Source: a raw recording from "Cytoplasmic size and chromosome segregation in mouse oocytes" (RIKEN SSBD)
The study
The authors artificially halve or double the cytoplasm of mouse oocytes, film controls alongside, and test whether cytoplasmic size affects the spindle, which has no centrosomes, and chromosome segregation in meiosis I.

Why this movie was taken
It is one of many recordings made to compare oocytes of different cytoplasmic size. Whether this oocyte is halved, doubled or a control was not recorded, nor was the stage at the first frame. Left panel: confocal fluorescence, a maximum projection of 11 planes 4 µm apart, so depth is lost. No markers are named: green (EGFP) is probably spindle microtubules and magenta (mCherry) probably chromosomes, both inferred. Right panel: transmitted light, middle plane only. There are 200 frames about 5.04 min apart, from 0 to 1003 min; 0.119 µm per pixel, each panel 53 µm wide. Images are smoothed, gamma 0.8, with fixed contrast per channel; bleaching is uncorrected. Jumps of the whole field are probably the microscope re-centring on the chromosomes. 15 frames are missing and black. The recording was not chosen for what it shows and may be uneventful.

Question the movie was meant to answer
How do the two labelled signals change in shape, position and arrangement over time in this oocyte, and do the chromosomes segregate, and if so when and how?

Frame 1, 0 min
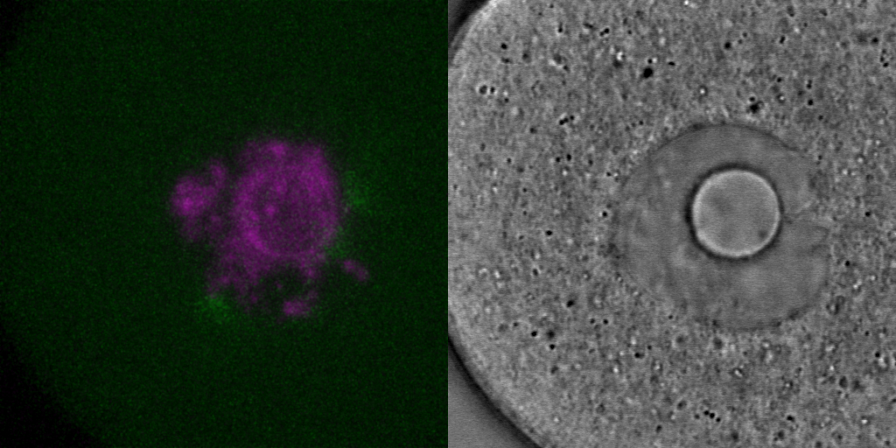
This is a mouse oocyte still in, or just leaving, prophase I arrest: the large nucleus, the germinal vesicle, remains a clear, organelle-free compartment about 25 µm across around one round nucleolus. The presumed chromosome signal forms a shell around the nucleolus with clumps extending outward, consistent with condensing bivalents, some of them nucleolus-associated.

The faint presumed microtubule signal is concentrated in a few patches around the nucleus, probably acentriolar microtubule-organizing centers (MTOCs). One lies beside a notch in the nuclear outline, consistent with the envelope invaginations that hold stretching MTOCs before breakdown in other mouse oocytes (PMC4501430). No spindle is present, and the even signal elsewhere is probably unpolymerized tubulin or unbound marker.

Normally, rising CDK1 activity breaks down the envelope, microtubules grow around the chromosomes, and MTOCs and motors sort them into a bipolar spindle without centrosomes. Bivalents then align over hours. Once the spindle checkpoint is satisfied, APC/C triggers separase, homologs separate, and a small polar body is extruded. Cytoplasmic volume could alter this by changing the supply of spindle components or diluting nuclear factors and checkpoint signals. Only part of this cell is in view. The curve of its visible cortex suggests a diameter of about 75 µm, within the usual 70–80 µm for mouse oocytes (PMC4728387), but so short an arc cannot settle its size class.

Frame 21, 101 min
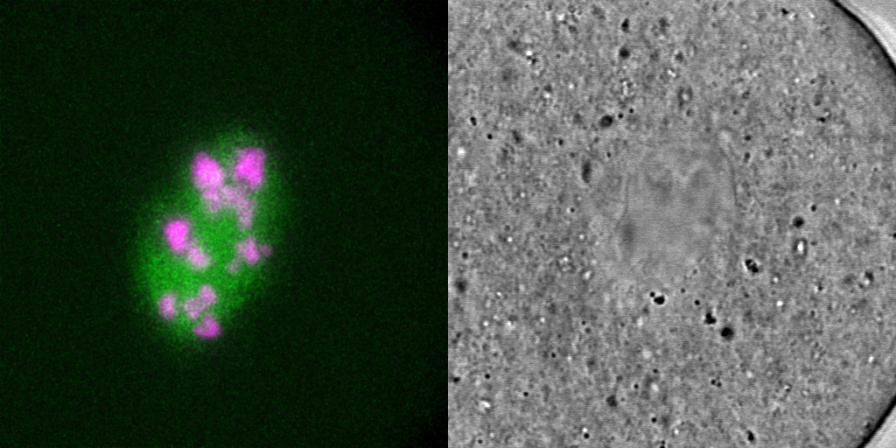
The oocyte has resumed meiosis: its germinal vesicle broke down between 50 and 60 min, and microtubules are now assembling around the chromosomes. Before breakdown, the presumed microtubule patches beside the nucleus reorganised. From about 10 to 30 min a thin ribbon grew across the projected nucleus and joined two of them, then it faded by 40 min, and by 55 min many small foci surrounded the nucleus. This fits MTOCs being stretched and fragmented along the envelope, which dynein anchored by BicD2 does in other mouse oocytes (PMC4501430). Meanwhile the chromatin condensed into thicker strands while its shell still surrounded the nucleolus.

By 60 min the nuclear outline and nucleolus had gone, as expected when CDK1 phosphorylation disassembles lamins, pores and nucleolar material, and the chromosomes then drew into a compact group. Presumed microtubules lay as several clumps around this group at 66 min, spread between the chromosomes by 76 min and thickened by 101 min into an elongated mass about 26 by 15 µm. RanGTP near chromatin, with MTOCs, probably drives this growth. The mass is longer than wide, but has no distinct poles. Bivalents sit in clumps, many near its edge, consistent with microtubules pushing them outward in early prometaphase. Overlap in projection prevents counting them, and they have not aligned.

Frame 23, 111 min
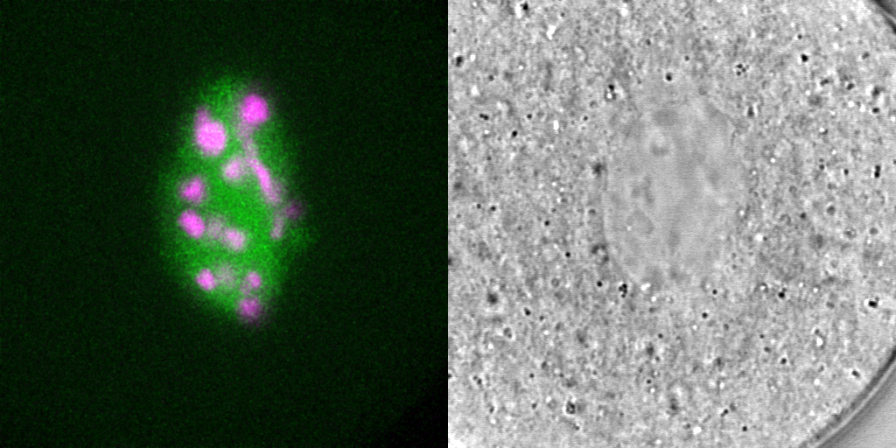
The microtubule mass is still growing and is starting to pull the chromosome clumps apart, so the oocyte is in early prometaphase with no sign of segregation. The presumed microtubules now extend over about 30 µm, up from 26, while their width has changed little, and the chromosomes spread with them. One large clump along the side lengthened by 106 min and then resolved into two bodies. On the opposite side, chromatin became a thin rod several micrometres long. It is probably a bivalent stretched along the microtubules, although a chain of overlapping bivalents would look similar in projection.

Elsewhere in mouse oocytes, kinesin-5 slides antiparallel microtubules apart, and chromokinesins and lateral microtubule contacts carry bivalents outward before stable end-on attachment. Those forces probably act here. The ends remain broad, so bipolarity is not established. Organelles stay out of a clear oval around the assembly, which microtubules and surrounding membranes may maintain, since the nuclear envelope has already broken down.

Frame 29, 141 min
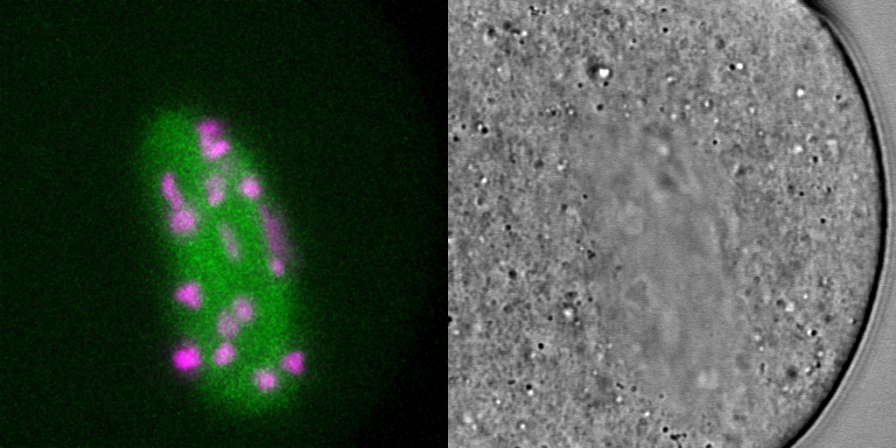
The oocyte has lengthened its microtubule mass into a barrel with a clear long axis, spreading the bivalents along it, and the whole assembly has moved toward the cortex. The presumed spindle grew from about 30 to 38 µm, more than half of this by 121 min, while its width stayed near 15 µm; the organelle-poor zone lengthened with it. The projected barrel grew by over a third, but the signal summed over it rose only about a tenth. Existing microtubules are therefore probably being slid apart along the axis, as kinesin-5 does in other oocytes (PMC12457643), with limited net growth, although projection hides depth. Both ends remain broad, so the spindle has an axis but no focused poles.

The bivalents are scattered over most of the length, some close to either end and many along the sides. This is not anaphase: there are no two separate groups, and breakdown was only 80–90 min ago. Bivalents are probably carried along by lateral attachments. Some chromatin lies as rods parallel to the axis, and one clump has resolved into a rod and a compact body, consistent with stretching under tension, although overlap remains possible.

The centre of the chromosome group came from about 32 to 24 µm from the visible cortex since 111 min. Actin-based spindle migration or cell rotation could do this.

The length exceeds the 34 µm average of one set of control mouse oocytes (PMC7341875), but does not establish cytoplasmic size.

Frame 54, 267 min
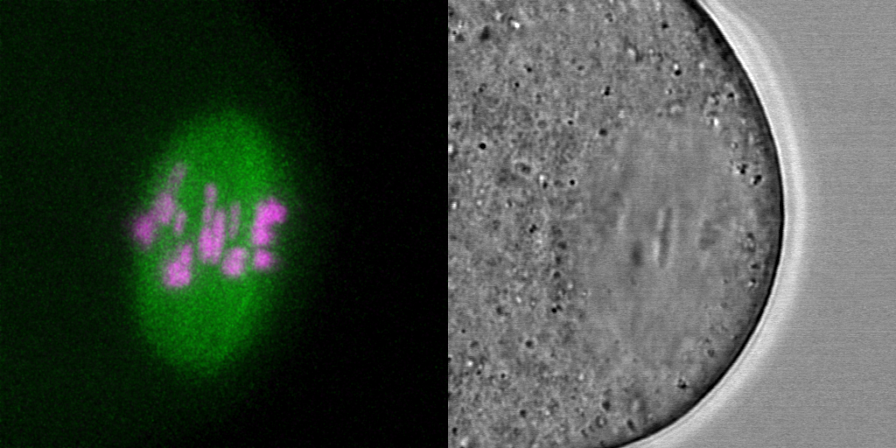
The oocyte has brought its bivalents from all along the spindle to a loose band across its middle, moving from early to late prometaphase. Until about 176 min they remained scattered over about 33 µm, and at 217 min a few still lay near the ends. The main gathering came between 217 and 247 min, and the chromatin now occupies about 14 µm of the axis. Many bivalents are rods parallel to the spindle axis, as expected if homologous kinetochores are pulled toward opposite poles. Kinetochore attachments, with chromokinesin pushing, probably drive this. The band is still ragged, and homologs have not segregated.

The presumed spindle reached its greatest length, about 40 µm, around 156–176 min, then shortened to about 31 µm while widening from about 15 to 18 µm. Roughly half of that shortening came before the main gathering of bivalents, so congression cannot be its only cause. Greater inward sliding or a looser packing of microtubules could explain the change in shape. Its ends are rounded rather than sharply focused.

The spindle also continued toward the cortex side-on, mostly before about 192 min and therefore before the bivalents aligned. The centre of the chromosome group came from about 24 to 15 µm from the cortex and has changed little since. In other oocytes actin moves spindles to the cortex, but cell rotation could contribute here.

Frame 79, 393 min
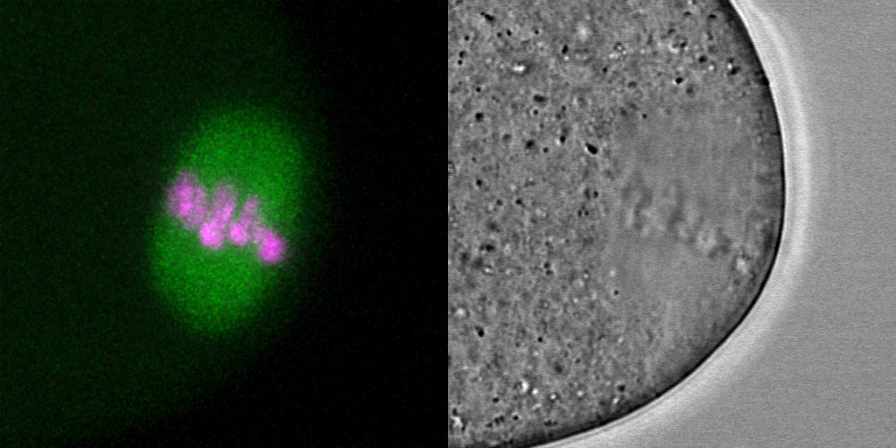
The oocyte is now at, or close to, metaphase I: its bivalents form a compact plate across the spindle, about 7 µm deep along the axis compared with about 14 µm before. Alignment was not one-way. At 287 min two bodies lay toward one pole, and at 307–378 min one or two others sat off the plate on the opposite side, although the main band was already tight by 333 min. The stragglers joined at about 383 min. Such excursions fit unstable attachments being released and remade, which Aurora B/C kinases promote in other mouse oocytes, though spindle rotation in projection could shift positions too.

The presumed spindle shortened gradually to about 27 µm with broad, rounded ends. The signal summed over it fell by about a quarter since 267 min, while the cytoplasmic signal held steady. The spindle therefore probably lost microtubules as well as being drawn in by inward forces, although projection cannot show its full volume. It remains side-on beneath the cortex, so neither pole is yet placed for polar-body extrusion. Homologs have not segregated some 5.5 h after breakdown; checkpoint signalling probably still restrains APC/C, though no marker reports it.

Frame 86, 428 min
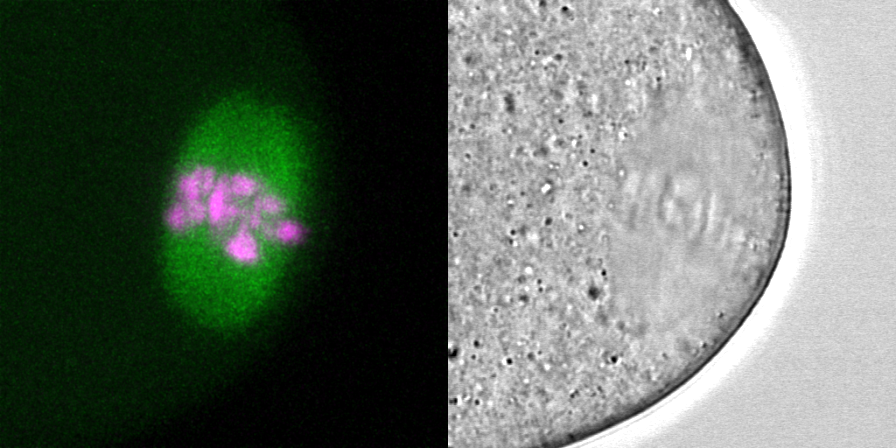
The oocyte remains in metaphase I, with no clear homolog separation more than 6 h after envelope breakdown, but its bivalents have become less tightly aligned. One body projected from the plate toward one pole by 398 min and was still offset at 428 min. Meanwhile the band deepened, mostly after 413 min, from about 7 to roughly 10 µm along the spindle axis. Alignment at 393 min was therefore not a settled endpoint.

Within the band, transmitted light resolves several rods parallel to the axis at 418–428 min, consistent with bivalents under tension between opposite poles. Continued attachment turnover could let them oscillate, but a tilting plate would also look deeper in projection. The first loosening of homologs is possible; however, chromatin has not split into two sets with a clear gap.

The presumed spindle keeps its broad ends, its length of about 28–29 µm and its side-on position beneath the cortex. No polar body protrusion has formed, so the next frames must show whether this spreading becomes anaphase.

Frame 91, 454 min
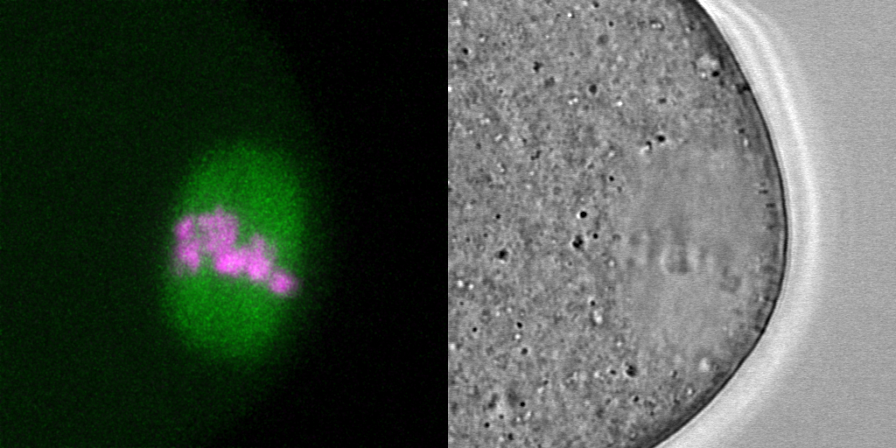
The oocyte has pulled its bivalents back into a tighter band, so the loosening at 428 min was a reversible excursion within metaphase I rather than the start of anaphase. The body offset toward one pole was still there at 433 min but had merged into the band by 444 min. The chromatin did not split into two sets, and cohesin therefore probably still holds the homologs together. Its return fits release and remaking of kinetochore attachments plus chromokinesin pushing, although rotation of the spindle could also narrow the projected band.

The plate is not square to the spindle: from 444 to 454 min it runs obliquely, with the cortex-side bivalents nearer one pole. Unequal pulling across the broad spindle is a possible cause, as is a tilted view.

The presumed spindle is about 27 µm long, at most slightly shorter, and remains side-on beneath the cortex with no polar body. About 6.5 h after breakdown, APC/C is probably not yet active enough to trigger separation.

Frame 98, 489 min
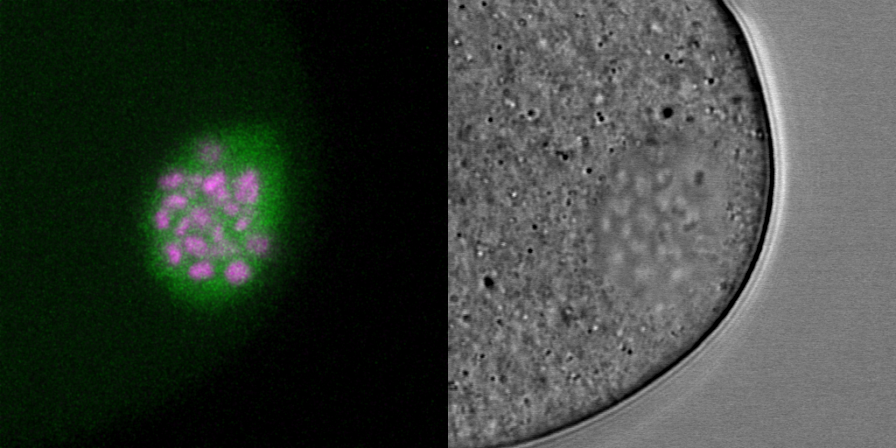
The oocyte has probably turned its metaphase I spindle toward the line of sight, so we now look down on the plate rather than along its edge. The chromosome band broadened by 459 min, and by 474 min it had become a field of separate bodies, now about 14 by 17 µm. The presumed spindle's projected length fell from about 26 to 22 µm, making it rounder. Many bodies appear together in the single transmitted-light plane, as expected of a plate lying nearly in that plane; this argues against bivalents scattering along the spindle.

Roughly 20 bodies can be distinguished, close to the 20 bivalents of a mouse oocyte and far from 40 separated homologs. Overlap makes the count approximate, and an anaphase seen end-on would be partly hidden. Actin-driven spindle rotation or rolling of the whole oocyte could explain the turn. Tilt may therefore account for more of the 428 min loosening than the reversible excursion I inferred. No polar body is visible.

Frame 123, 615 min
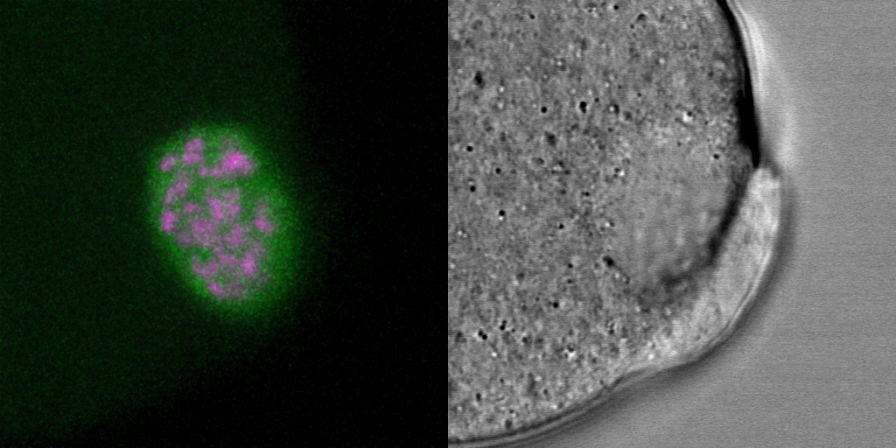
The oocyte held metaphase I for at least another 120 min and then, between 610 and 615 min, probably entered anaphase I, about 9 h after envelope breakdown. Through 610 min the bivalents stayed in one plate seen nearly face-on, with separate bodies visible in the single transmitted-light plane and the cortex over them smooth, which supports the turned spindle inferred at 489 min.

By 615 min those bodies had faded from that plane. Chromatin now fills about 14 by 19 µm of the projection, up from about 12 by 15, as dimmer and more overlapping pieces. This fits homologs leaving the plate toward poles above and below it, but the projection hides any gap, and disturbance of the light path by the deforming cortex could also blur them.

Within the same 5 min the cortex over the spindle has bulged into an organelle-poor crescent roughly 25 µm long, probably the start of polar-body extrusion. In other mouse oocytes, falling CDK1 activity at anaphase triggers actin assembly that drives the spindle into the cortex and makes it protrude (PMC6168559). That, with APC/C activation and cohesin cleavage, would explain changes this closely timed; a completed polar body is not yet visible.

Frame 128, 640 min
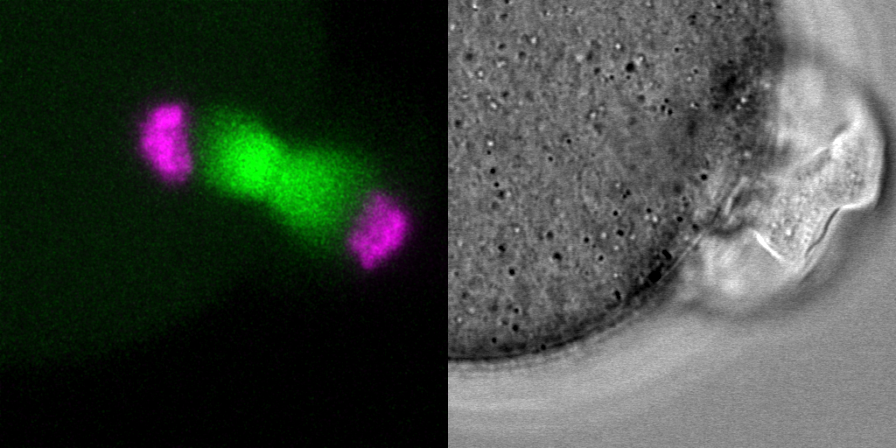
The oocyte has segregated its homologs and is now dividing asymmetrically. By 620 min there are two chromosome sets about 18 µm apart, confirming that anaphase I was under way around 615 min. They reach about 27 µm by 630 min and then hold near that distance, although the spindle turned back into view, so projection exaggerates the early speed. No lagging chromosome is visible, but individual chromosomes cannot be counted as each set compacts.

Presumed microtubules fill the space between the sets, consistent with a central spindle whose antiparallel sliding helped push them apart. A faint dark line crosses the midzone at 625–630 min, perhaps dense overlap that excludes the label. From 635 min the midzone narrows from about 15 to 7–8 µm and brightens, as expected when an actomyosin ring compacts it.

The cortical bulge has become a polar body holding the outer set. The spindle swung more nearly end-on to the cortex. Its crumpled outline may reflect cortical contractility; microtubules still cross the neck, so abscission is not shown.

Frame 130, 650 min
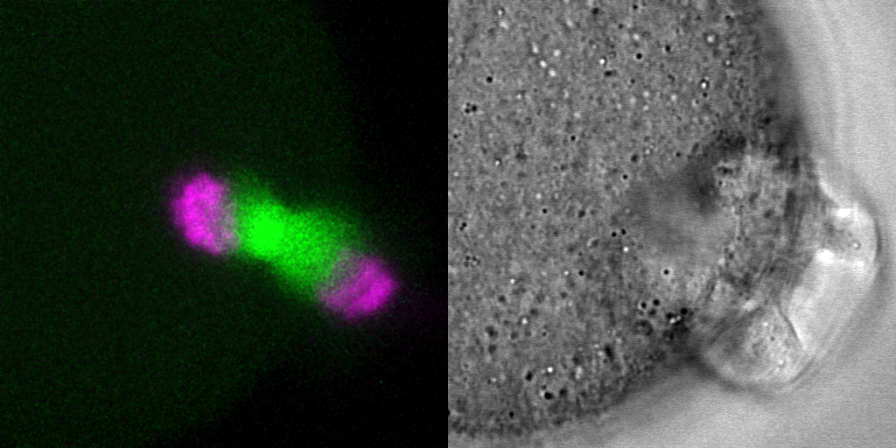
The oocyte is in late anaphase or telophase I. Its two chromosome sets remain separate at opposite ends of the microtubule bridge, but their projected distance has fallen from about 27 to 20 µm. The division has probably tilted toward the line of sight rather than drawn the homologs back together: both sets now look broader along the axis, and their inward-facing sides overlap the presumed microtubules, as expected when flattened plates are viewed obliquely. The changed view of the polar body in the single transmitted-light plane fits this, although modest spindle shortening cannot be excluded.

The bridge keeps its waist of about 7–8 µm, so the cleavage ring has not visibly closed further. Microtubules remain brightest just on the oocyte side of the waist, probably where central-spindle bundles are dense, though tilt would also raise their projected brightness. The inner set lies in an organelle-poor zone beneath the cortex. Clear lobes persist on the polar-body side, suggesting a still-deforming cortex, and abscission has not been shown.

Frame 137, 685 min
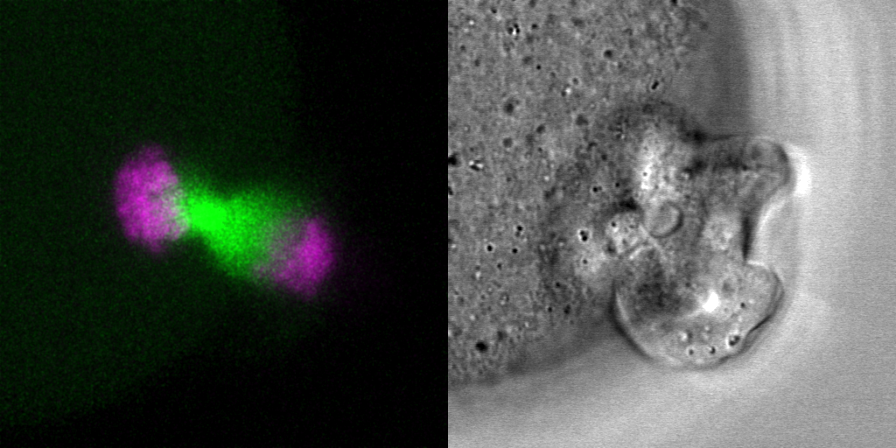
The oocyte is advancing cytokinesis, tightening the neck around the central spindle while its homologs stay apart. The projected distance between chromosome sets holds near 20 µm, but the microtubule waist narrows from about 7 to 5 µm, mostly by 675 min, and brightens. This fits an actomyosin ring compacting antiparallel bundles. From 660 min a smooth, roughly 4 µm oval outline follows the waist in transmitted light; it may be the neck itself seen obliquely, although a vesicle is possible.

The waist lies about twice as far from the polar-body set as from the oocyte set, so the ring appears to be closing off-center along the spindle. Microtubules fan broadly into the polar body, leaving only a short segment on the oocyte side.

Polar-body lobes swell and retract between frames, suggesting blebbing as contractile cortex pushes cytoplasm into weaker regions. Microtubules still cross the neck, so abscission is not shown, and no metaphase II spindle has formed.

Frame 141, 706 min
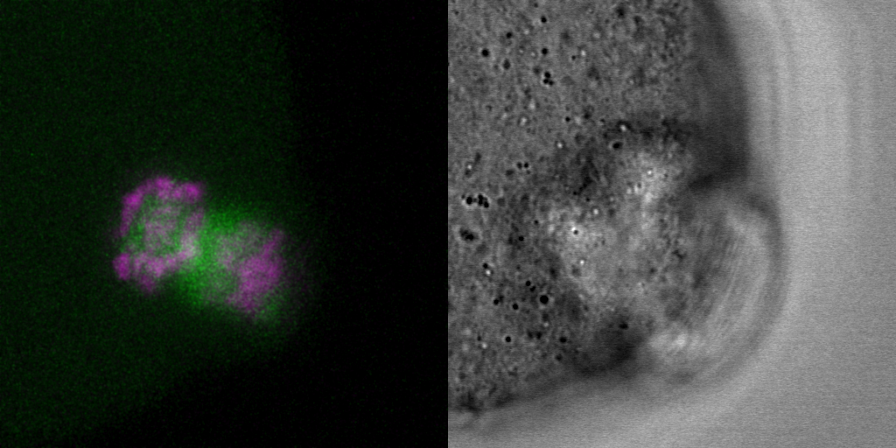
The oocyte is leaving telophase I: its dense central spindle is coming apart, and the chromosomes it kept are opening into a ring with microtubules inside. The midzone was still a bright, narrow focus at 691 min and lay against the inner chromosome set at 696 min, but by 706 min only diffuse microtubules remain. Tilt alone should not erase that focus in a maximum projection, so its bundles have probably disassembled, although part may have left the imaged depth.

The oocyte's set loosened into clumps by 696 min and now outlines a ring about 11 by 13 µm. Microtubules within it could be the start of the metaphase II spindle, pushing chromosomes outward, or old spindle remnants viewed through a tilted plate; no bipolar spindle is visible. The projected gap between sets fell from about 20 to 12–13 µm, probably through further tilting, though spindle collapse may contribute.

The polar body's lobes smoothed into a rounded cap by 696 min, suggesting calmer cortical contractility. Abscission remains unproven.

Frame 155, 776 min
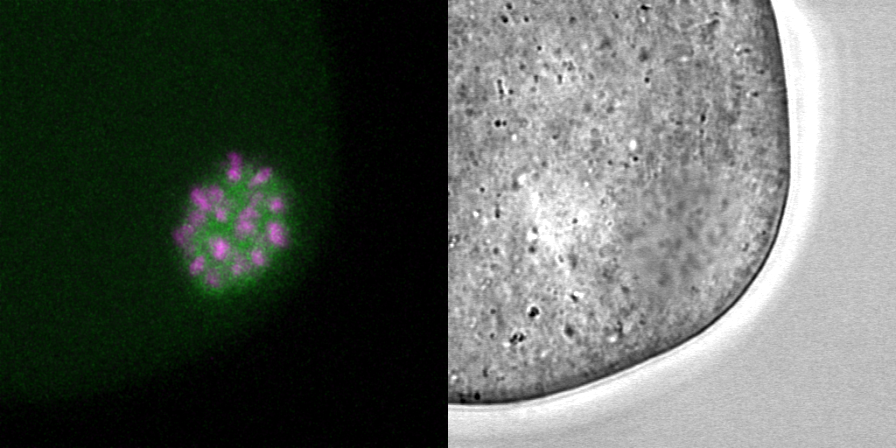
The oocyte has gone straight from telophase I into building its second meiotic spindle, without reforming a nucleus. Microtubules spread among the loosening chromosomes by 716 min, while the polar body slid across the oocyte so that the two chromosome sets overlapped in projection. The microtubules formed three lobes at 731 min, but they do not show a three-poled spindle. By 736 min one lobe had separated as a faint patch of chromatin about 13 µm away, with weak microtubule signal of its own, and is probably the polar body's set. The oocyte's own microtubules then formed one elongated mass, which was compact and about 16 µm across by 741 min. Persistent or rebounding CDK1 activity probably drives this assembly.

From 751 min separate rods, many at the rim pointing outward, occupy a disc now about 14 by 17 µm. Several share the single transmitted-light plane inside an organelle-poor zone near the cortex. This fits a face-on plate in late prometaphase or metaphase II, with poles hidden above and below. It also favours the 706 min microtubules being an early second spindle.

The faint second set is gone at 741 min, as a different optical plane comes into view and the cortex sharpens. It therefore probably left the imaged depth with the polar body, which had already moved over the oocyte. Roughly 20 bodies, rather than 40, argue against the sets having merged.

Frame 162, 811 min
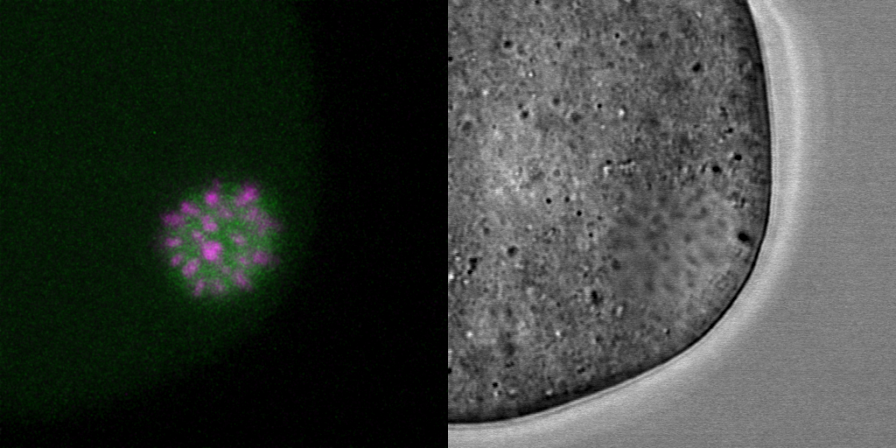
The oocyte is holding its second meiotic chromosomes in a plate without separating sister chromatids, and the plate has become more orderly. About 20 bodies, an approximate count, still fill one disc, whose outline rounded from about 14 by 17 µm to 14 by 14 µm, mostly by 796 min. Rods at the rim point outward and more compact bodies lie inside, a rosette persisting through 811 min. This favours a settled metaphase II plate seen face-on.

The presumed microtubules, brighter along one edge at 776 min, now spread more evenly among the chromosomes. Final alignment of chromosomes could explain both changes, but so could a small rotation bringing the spindle axis closer to the line of sight.

The organelle-poor zone stays beside the visible cortex. If the poles lie above and below the plate, the spindle runs roughly parallel to that cortex, as in other mouse metaphase II oocytes. Cytostatic factor, acting through Emi2 inhibition of APC/C, probably maintains the arrest; nothing here reports it directly. The polar body remains out of view.

